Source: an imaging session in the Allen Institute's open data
# When a repeated film gives way to new ones, two groups of inhibitory neurons part company

A mouse had watched the same 81-second film twenty times in a row. Then a different clip came on. In its primary visual cortex, about a hundred inhibitory neurons, most of them near the surface, became a third brighter with activity. A smaller, scattered group dimmed by a fifth. The mouse did not run for another 50 seconds, and the average signal in the surrounding tissue barely moved. The gap later narrowed, but relative to the other cells neither group went back to its former level in the remaining 24 minutes.

The same cells held a second surprise. A twitch that rocked the running wheel by a few millimetres recruited them more strongly than an average cut from one clip to the next. Together these observations suggest that inhibition here has two parts. One is a fast signal shared across depths. The other is a slow setting, expressed mainly in the upper layers, that follows the animal's state, the pictures and perhaps their familiarity.

## The cells and the experiment

Inhibitory neurons make up roughly a fifth of cortical neurons, and other work has sorted them into families with different targets. Parvalbumin cells inhibit the bodies of excitatory neurons. Somatostatin cells inhibit their dendrites. VIP cells, common in upper layer 2/3, mainly inhibit somatostatin cells and are inhibited by them in return. Layer 1 has its own interneurons, which sit among fibres from distant parts of the brain and produce prolonged inhibition of dendritic tips (Abs et al., 2018). A shift of activity between families therefore changes where excitatory neurons are inhibited, even if the total stays the same.

In this five-month-old male mouse, all these families were targeted with one calcium indicator, jGCaMP8s. They were recorded together but cannot be told apart, so every family name attached to a result below is a guess. A two-photon microscope followed 545 cells about eleven times a second, at eight depths from 40 to 320 µm in a column 400 µm wide. This spans layer 1 to about the top of layer 4. "Upper cells" here are the 205 at 40–120 µm, and "deep cells" are the 219 at 240–320 µm. Changes in activity are percentage changes in fluorescence, corrected for the neuropil, the mesh of labelled fibres around each cell.

The head-fixed mouse had no task. Over 76 minutes it saw 28 clips once each, then the repeated film for 27 minutes, then 27 more clips once each. "New" means new within this session. It ran for only 6% of the time, in 20 main bouts, at a median of 6 cm/s.

Two limits matter throughout. The pictures were not available, so no response can be tied to a particular visual feature. The focus also drifted, enough to change the median cell's resting brightness 2.7-fold over the session. Abrupt changes are therefore much more trustworthy than gradual ones.

## Two groups part company when repetition ends

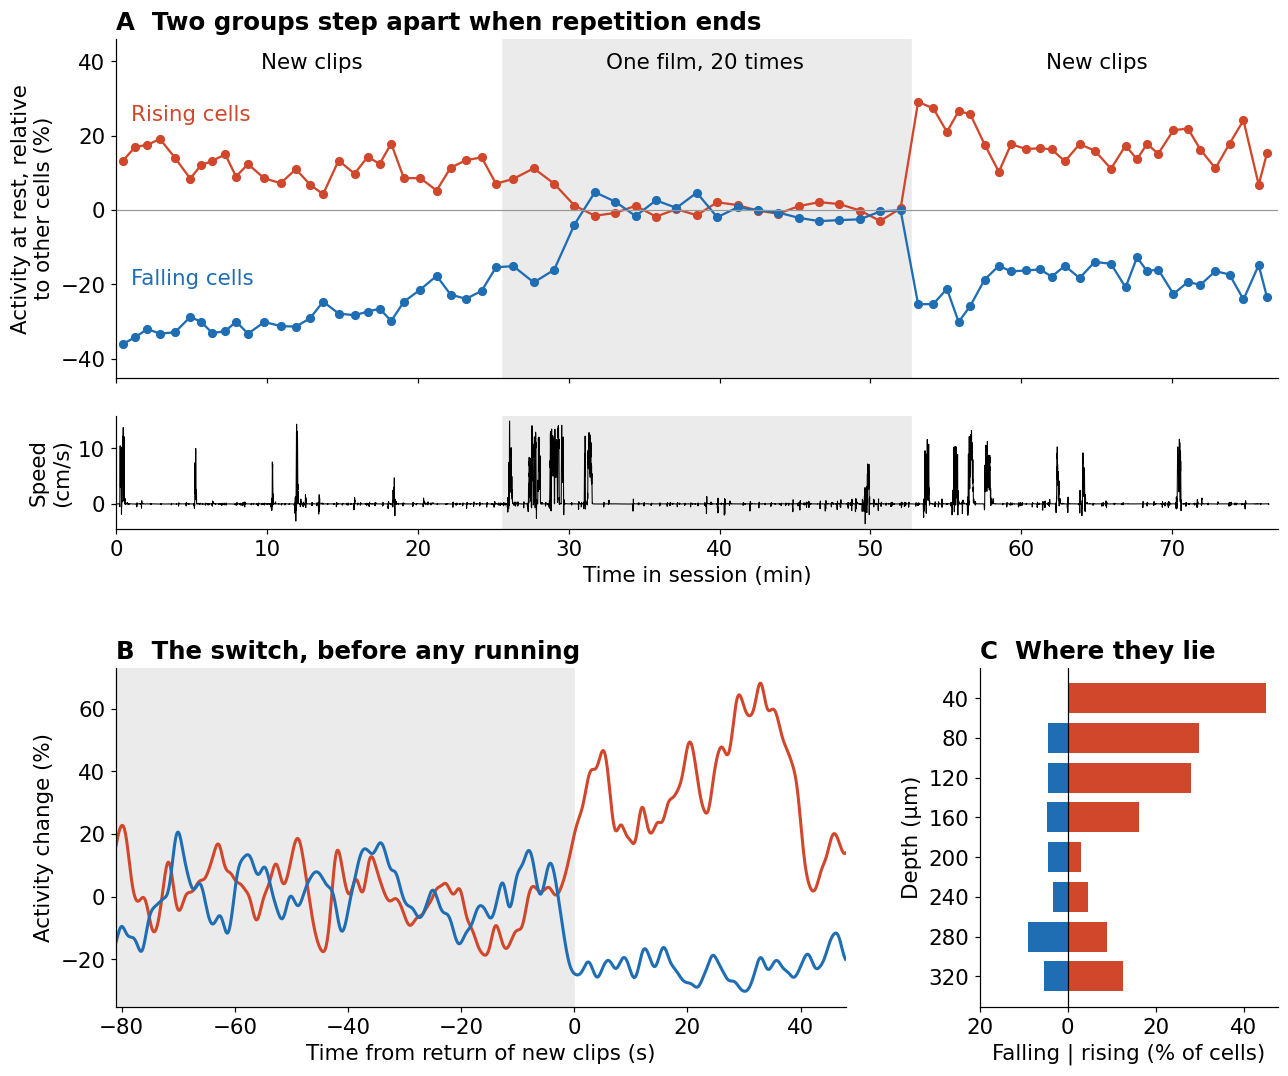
The return of new clips affected the top of the column far more than the bottom. In the first 48 seconds, the median upper cell was 10% more active than during the last two showings of the film. The median deep cell changed by 1%. At 57 other clip boundaries, upper cells at rest never rose by more than 5%.

Ninety-eight cells, 18% of the population, rose well beyond their usual variation between clips, typically by about a third (panel B). At other boundaries typically three cells did so, and never more than 27. These "rising" cells made up 45% of the cells at 40 µm, 30% at 80–120 µm and at most 12% from 200 µm down (panel C). Twenty-eight "falling" cells dropped by about 21%. They were absent at 40 µm and spread thinly over all the other depths. The remaining cells changed by 2–3%.

A count of 28 falling cells is not remarkable in itself, since three other boundaries produced more. What marks both groups is an abrupt step that then lasted. In every one of the next 26 clips, which played no part in picking the cells, both groups stayed outside the range they had settled into during repetition (panel A). Rising cells averaged 17% above that level and falling cells 19% below it, with the widest separation in the first five minutes. These levels are relative to the other cells, which were slowly dimming.

Drift can keep a chosen group apart for many minutes, but it does not explain this step. With slow trends allowed for, the jump between the surrounding minutes was about +30% for rising cells and −25% for falling cells. Groups picked the same way at 30 other boundaries reached at most +15% and −13%. The lasting separation also held against cells that were drifting at the same rate, and the neuropil around both groups changed by 3% or less at the switch.

Other experiments suggest who these cells are. VIP cells are driven by novel images and suppressed by ones learned over days (Garrett et al., 2020). Somatostatin cells in layer 4 respond more to a grating that has become familiar over days (Hayden et al., 2021). The rising cells are plausibly VIP and layer 1 cells. The falling cells may be somatostatin cells, although running usually excites that family and did not excite them. If so, the new clips would have eased one source of inhibition on the dendrites of nearby excitatory neurons. Those neurons were not recorded.

## Familiarity, arousal and the pictures could each explain the split

Neither group stepped when the repetition began. In resting moments of the first three showings, rising cells were still about 9% above their eventual level and falling cells about 17% below it. Both arrived by the fifth showing, within about seven minutes, and stayed within 5% for the rest of the block. The same pictures thus came to evoke a different balance, as growing familiarity would predict. This change is less secure than the final step. Those resting moments total only a minute and a half, mostly between runs, and falling cells had already been brightening through the first block, probably from drift.

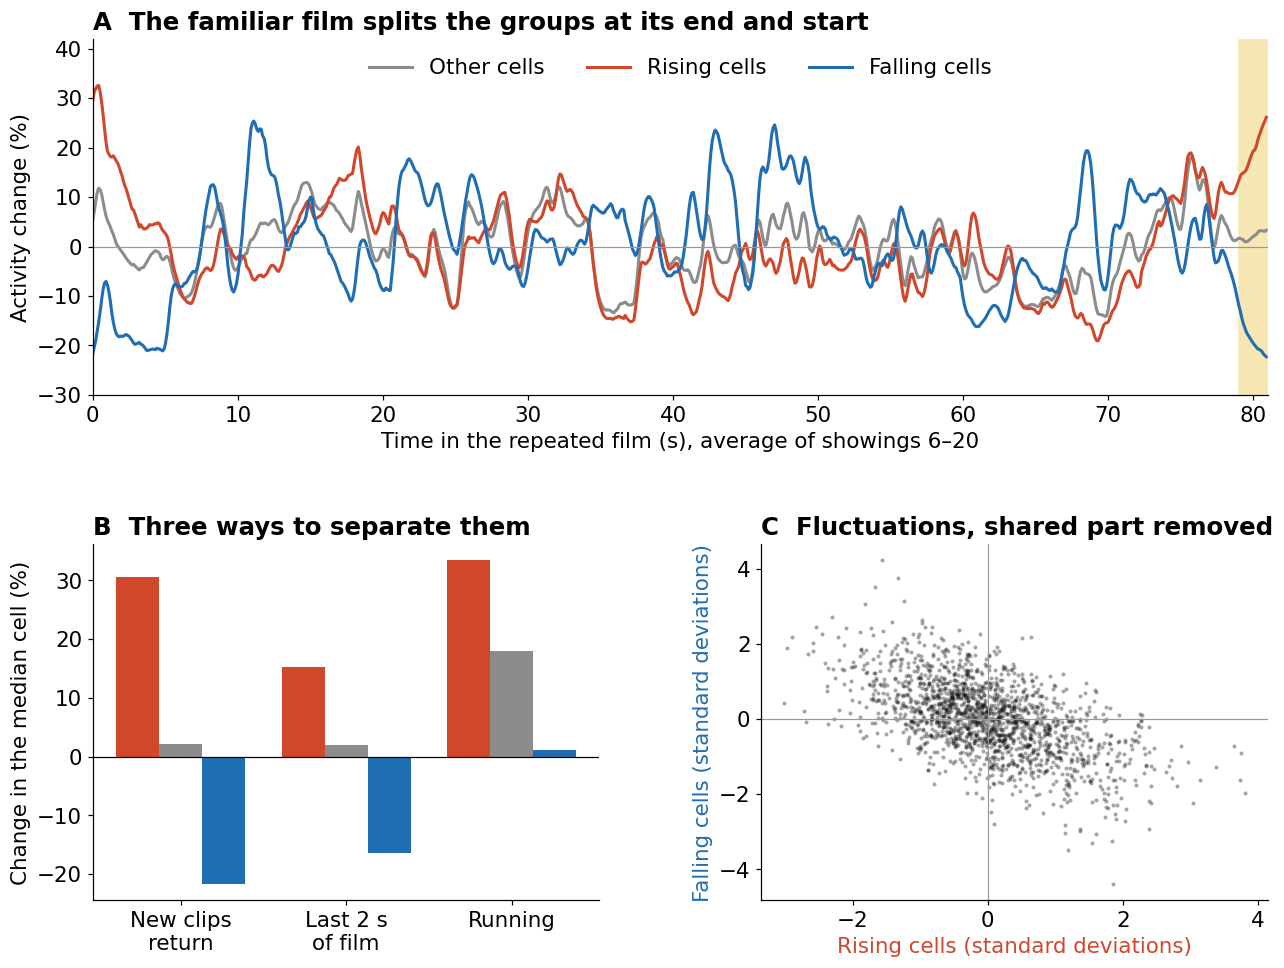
The pictures themselves could pull the groups apart. On ordinary showings, with the mouse at rest, the last two seconds of the familiar film raised the median rising cell by 15% and lowered the median falling cell by 16% (panel A, shaded, and panel B). Across all cells, this pattern closely resembled the response to the return of new clips (correlation 0.7). The split therefore needs no new clip, and it had already begun in the seconds before the switch.

Arousal is the third candidate. Twelve of the mouse's 20 running bouts began in the six minutes after one of the two block changes, periods that cover only 16% of the session. Its early running ended during the fifth showing, just when the cells settled. Running raised rising cells by about a third and the other cells by 18%, but left falling cells almost unchanged (panel B). Relative to the others, it thus moved both groups the same way as new clips did. The cells that running excited most also tended to rise most when new clips returned (correlation 0.51). Both groups switched before any running began, but a still mouse can be aroused.

One guess is that repetition lowered the animal's engagement, new material restored it, and upper interneurons followed through neuromodulatory or feedback input. The repeated film may also simply have suited the falling cells better than most clips did. A memory for the film stored within visual cortex is possible, but one repeated film in one mouse cannot establish it.

## Beneath a shared signal, the two groups move in opposition

The groups were already distinct in the first 25 minutes, long before the event that defined them. At rest, pairs of rising cells had an average correlation of 0.35 and pairs of falling cells 0.22. Mixed pairs averaged −0.03, in a population where the average pair reached 0.18. Falling cells also followed the film more faithfully, with a correlation between single showings of 0.56, against 0.39 for rising cells.

The groups' average responses to the film were opposed (−0.38), although only once the shared neuropil signal is removed. Their chance fluctuations around those averages look almost unrelated, but both groups ride on a fluctuation common to the whole population. With that set aside, a surge in one group tended to coincide with a dip in the other (−0.57; panel C above). Random groups from the same depths gave about zero.

This is what two groups would do if they shared excitation and inhibited each other, as VIP and somatostatin cells do. An input that pushes them in opposite directions would look the same, so the correlation does not prove a connection. The two families also have complementary preferences for contrast (Millman et al., 2020), which could explain why particular scenes separate the groups.

## A twitch recruits most of the column

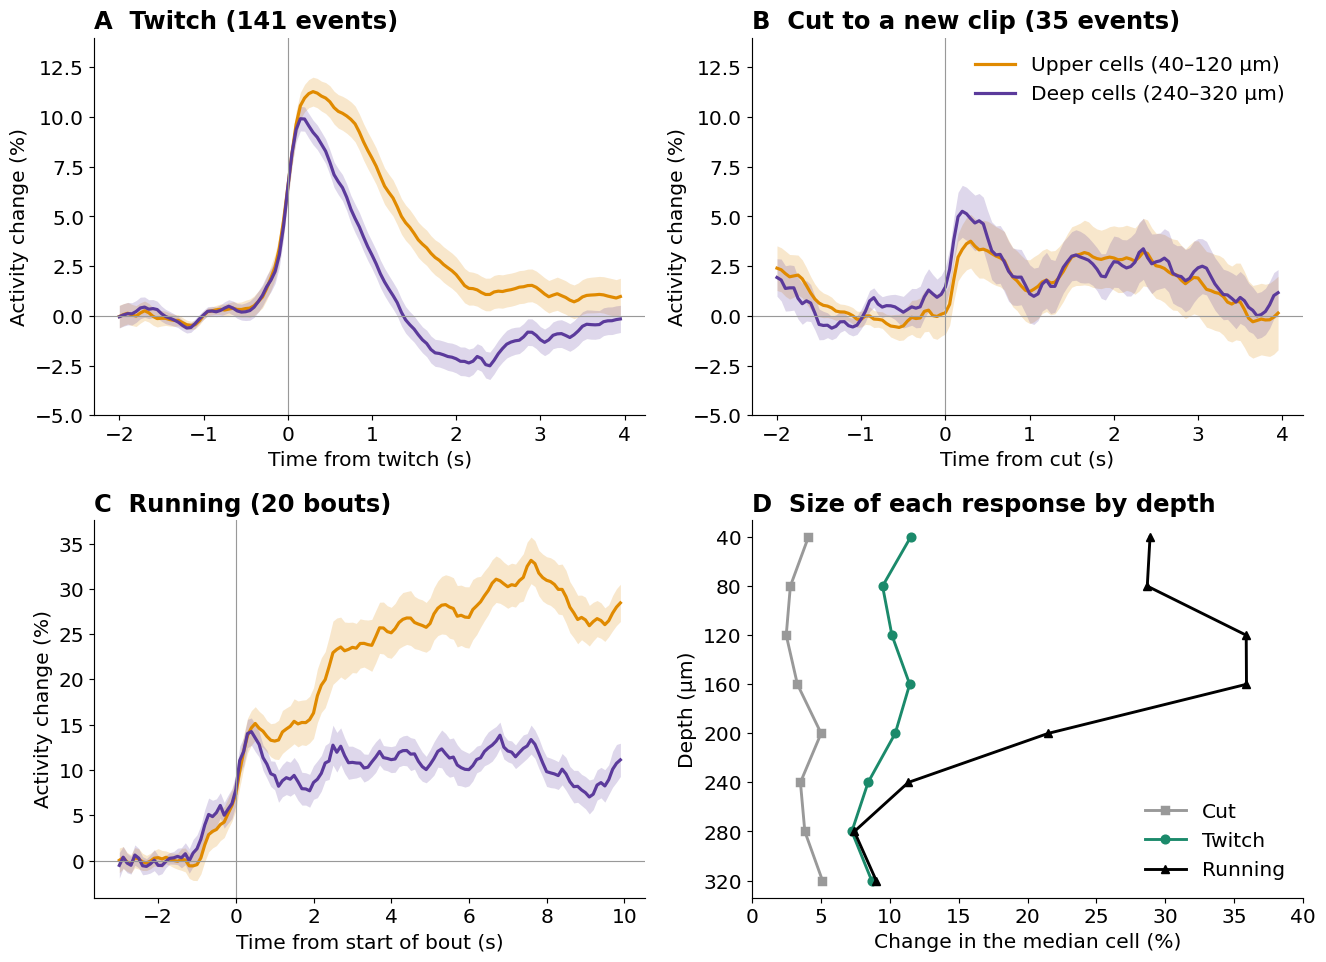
Between runs, the mouse made 141 isolated twitches. The median twitch lasted 0.6 seconds and rocked the wheel back and forth through about 4 mm. Eighty-eight percent of the cells were reliably excited by these movements, and almost none was suppressed. The population rose by 10% on average, compared with 4% after the 35 cuts between clips during which the mouse kept still (panels A and B; shading shows the standard error). The strongest surge evoked by the repeated film was 17%, so a twitch was a large event even by visual standards.

The size of the movement mattered little. The smallest third of twitches, about 1 mm, gave 8%, and the largest third, about 10 mm, gave 11%. Activity rose together with the movement, too closely to say which came first, and peaked about 0.2 seconds after the wheel registered it. Every depth took part, with median responses between 7% and 12%. Deep cells stayed above half their peak for 0.8 seconds and upper cells for 1.3 seconds.

The film itself could prompt movement. One two-second passage, about 15 seconds in, was accompanied by a movement on 10 of the 20 showings, more than chance allows (p = 0.001). Yet the pictures do not account for the neural response. The 50 twitches during the repeated film raised activity by 13%, whereas the same moments of film without movement raised it by 1%.

Displacement of the brain is also an unlikely cause. It should brighten cells on one side of the focal plane and dim those on the other, but cells drifting into and out of focus responded alike (11% and 10%). The neuropil brightened nearly as much as the cells. With its entire signal subtracted, two-thirds of cells were still reliably excited, and the median cell responded about twice as much to a twitch as to a cut.

Ramadan et al. (2022) found that fidgets engage up to 47% of excitatory neurons, similarly across layers and visual areas. The inhibitory share here is higher, although the criteria differ. The wide reach and weak dependence on size suggest a broadcast signal that a movement is starting. An accompanying eye movement could contribute, since saccades bring both image motion and a non-visual thalamic input to this area (Miura and Scanziani, 2022). No eye measurements were available to test this.

## Sustained running favours the upper layers

A running bout began much like a twitch, with upper and deep cells rising together by about 14%. Then they separated (panel C). Upper cells kept climbing for several seconds, while deep cells slipped back to a low plateau. During running, the median upper cell was 30% above rest and the median deep cell 9%. The effect peaked at 36% at 120–160 µm and fell to 7% at 280 µm (panel D). Upper cells exceeded deep cells in all 20 bouts. Overall, running excited 86% of cells and suppressed 3%.

Poorer visibility at depth is unlikely to explain the gradient. Deep cells responded to cuts at least as strongly as upper cells, and the difference held among the brightest cells (38% against 11%). The neuropil rose by about 10% at both the top and the bottom of the column.

Running raised the level of activity without amplifying the response to the film. In about two minutes of running during the early showings, the fast film-locked fluctuations of upper cells were the same size as at rest. Those of deep cells were about a quarter smaller.

Running is known to excite all the main interneuron families during visual stimulation (Pakan et al., 2016). Subtypes with more axon in layer 1 are the most active in aroused states, and this ordering follows their acetylcholine receptors (Bugeon et al., 2022). A plausible reading is that movement delivers two inputs: a brief one to all depths, and a slower cholinergic one that mainly upper cells are equipped to follow.

## Fifty interneurons identify the second of the film

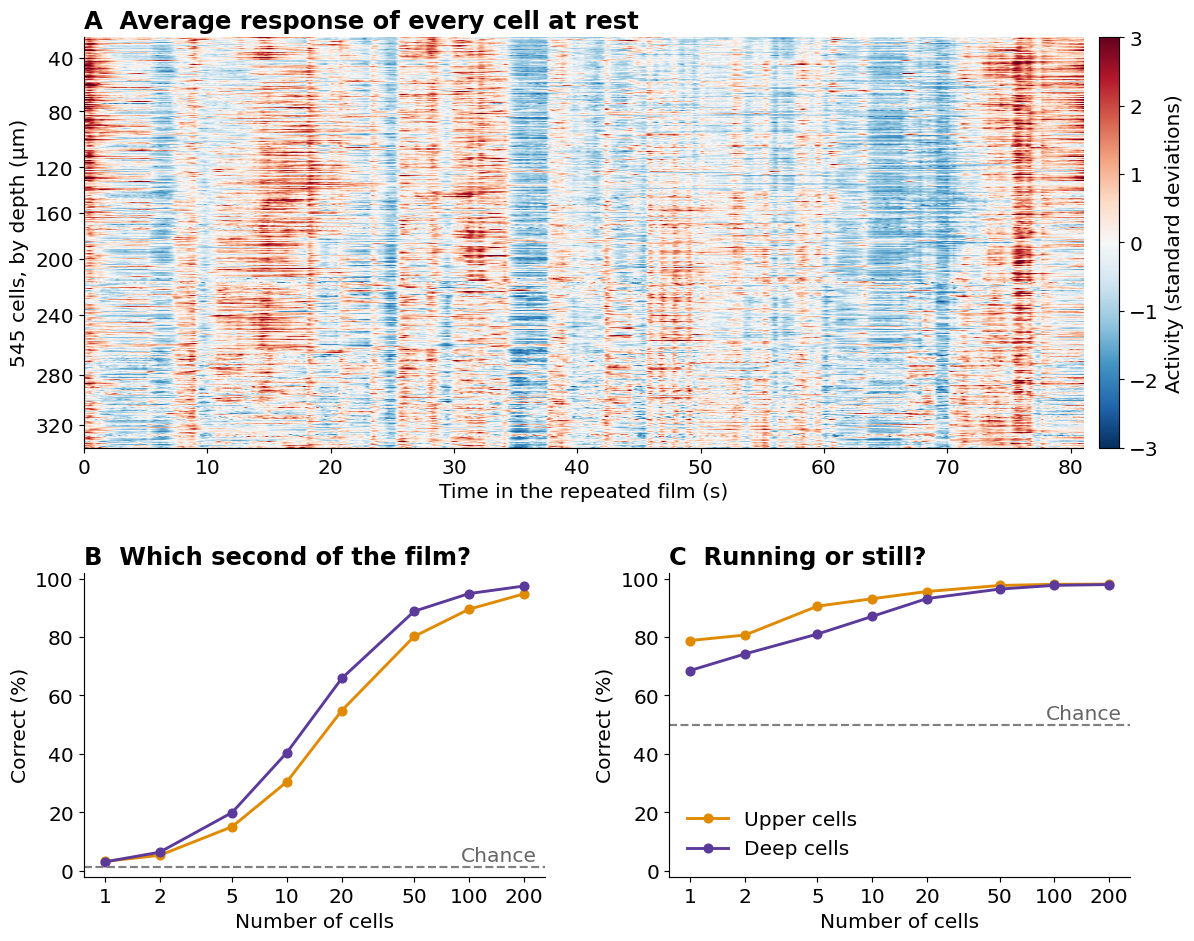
None of this means that the cells neglected the film. All but one of the 545 followed it more consistently than chance. The median correlation between two single showings was 0.41, and it was just as high at 40 µm (0.43). Much of the response was shared, as the vertical bands in panel A show. One common pattern carried 37% of the repeatable variation, and ten patterns carried 80%. When the last clip ended, 86% of cells became less active over the following seconds, by a median of 17% across all cells, although this happened only once.

The differences between cells were rich enough to identify which of the film's 81 seconds was on screen, in showings not used to learn the patterns. Chance is 1.2%. Ten randomly chosen cells were right 36% of the time, 20 cells 61%, 50 cells 86% and the whole population 98%. The population's average activity alone managed 3%. Even the neuropil patches together reached 97%, so the information extends to the surrounding inhibitory fibres. Removing their signal entirely left the cells' performance unchanged.

Deep cells were somewhat better at reporting the film, with 20 of them scoring 66% against 55% for upper cells (panel B). Upper cells were better at reporting behaviour. Five of them distinguished running from rest about 90% of the time, which took between 10 and 20 deep cells (panel C). Running disturbed small readouts learned mostly at rest, cutting the score of 50 cells from 86% to 52%. The whole population still scored 95%.

Depth also predicted which cells responded alike. The similarity of two cells' film responses fell from 0.36 at the same depth to 0.22 at 200 µm apart vertically. Sideways it fell only from 0.33 to 0.29 across the whole field. Interneurons are thought to pool many nearby excitatory neurons, which would explain the common pattern. The remaining differences probably reflect the layers and cell families from which each one draws its input.

## Calcium signals fade more slowly in upper cells

The film response of a deep cell lost half its resemblance to itself in 1.2 seconds. Upper cells took 1.7 seconds, and the rising group 2.5 seconds. Three seconds after a cut, the pattern across upper cells still correlated at 0.22 with the pattern just before it, against 0.07 for deep cells.

This need not be a memory of the previous scene. Fluctuations unrelated to the film also faded more slowly in upper cells, and brighter cells were slower, as expected if the indicator prolongs the signal. When each cell's slow decay is discounted to estimate its firing, the film response lasted about 0.4 seconds at both depths and the carry-over across cuts vanished. That estimate could hide some sustained firing, but slower clearance of calcium in upper interneurons is the simplest explanation. It may also account for their longer response to a twitch.

## What this column suggests

In this one mouse, interneurons at every depth followed the film and answered the start of a movement. They differed in their slow behaviour. Upper cells kept climbing during running and included most of the cells that rose when repetition ended. A small group, scattered below 40 µm, moved in opposition to those cells, gained almost nothing from running and was relatively most active during the repeated film. Whether that exchange reflects memory, wakefulness or the pictures themselves remains open. Alternating new clips with several different repeated films, with the pupil measured and the cell families identified, would separate the three.

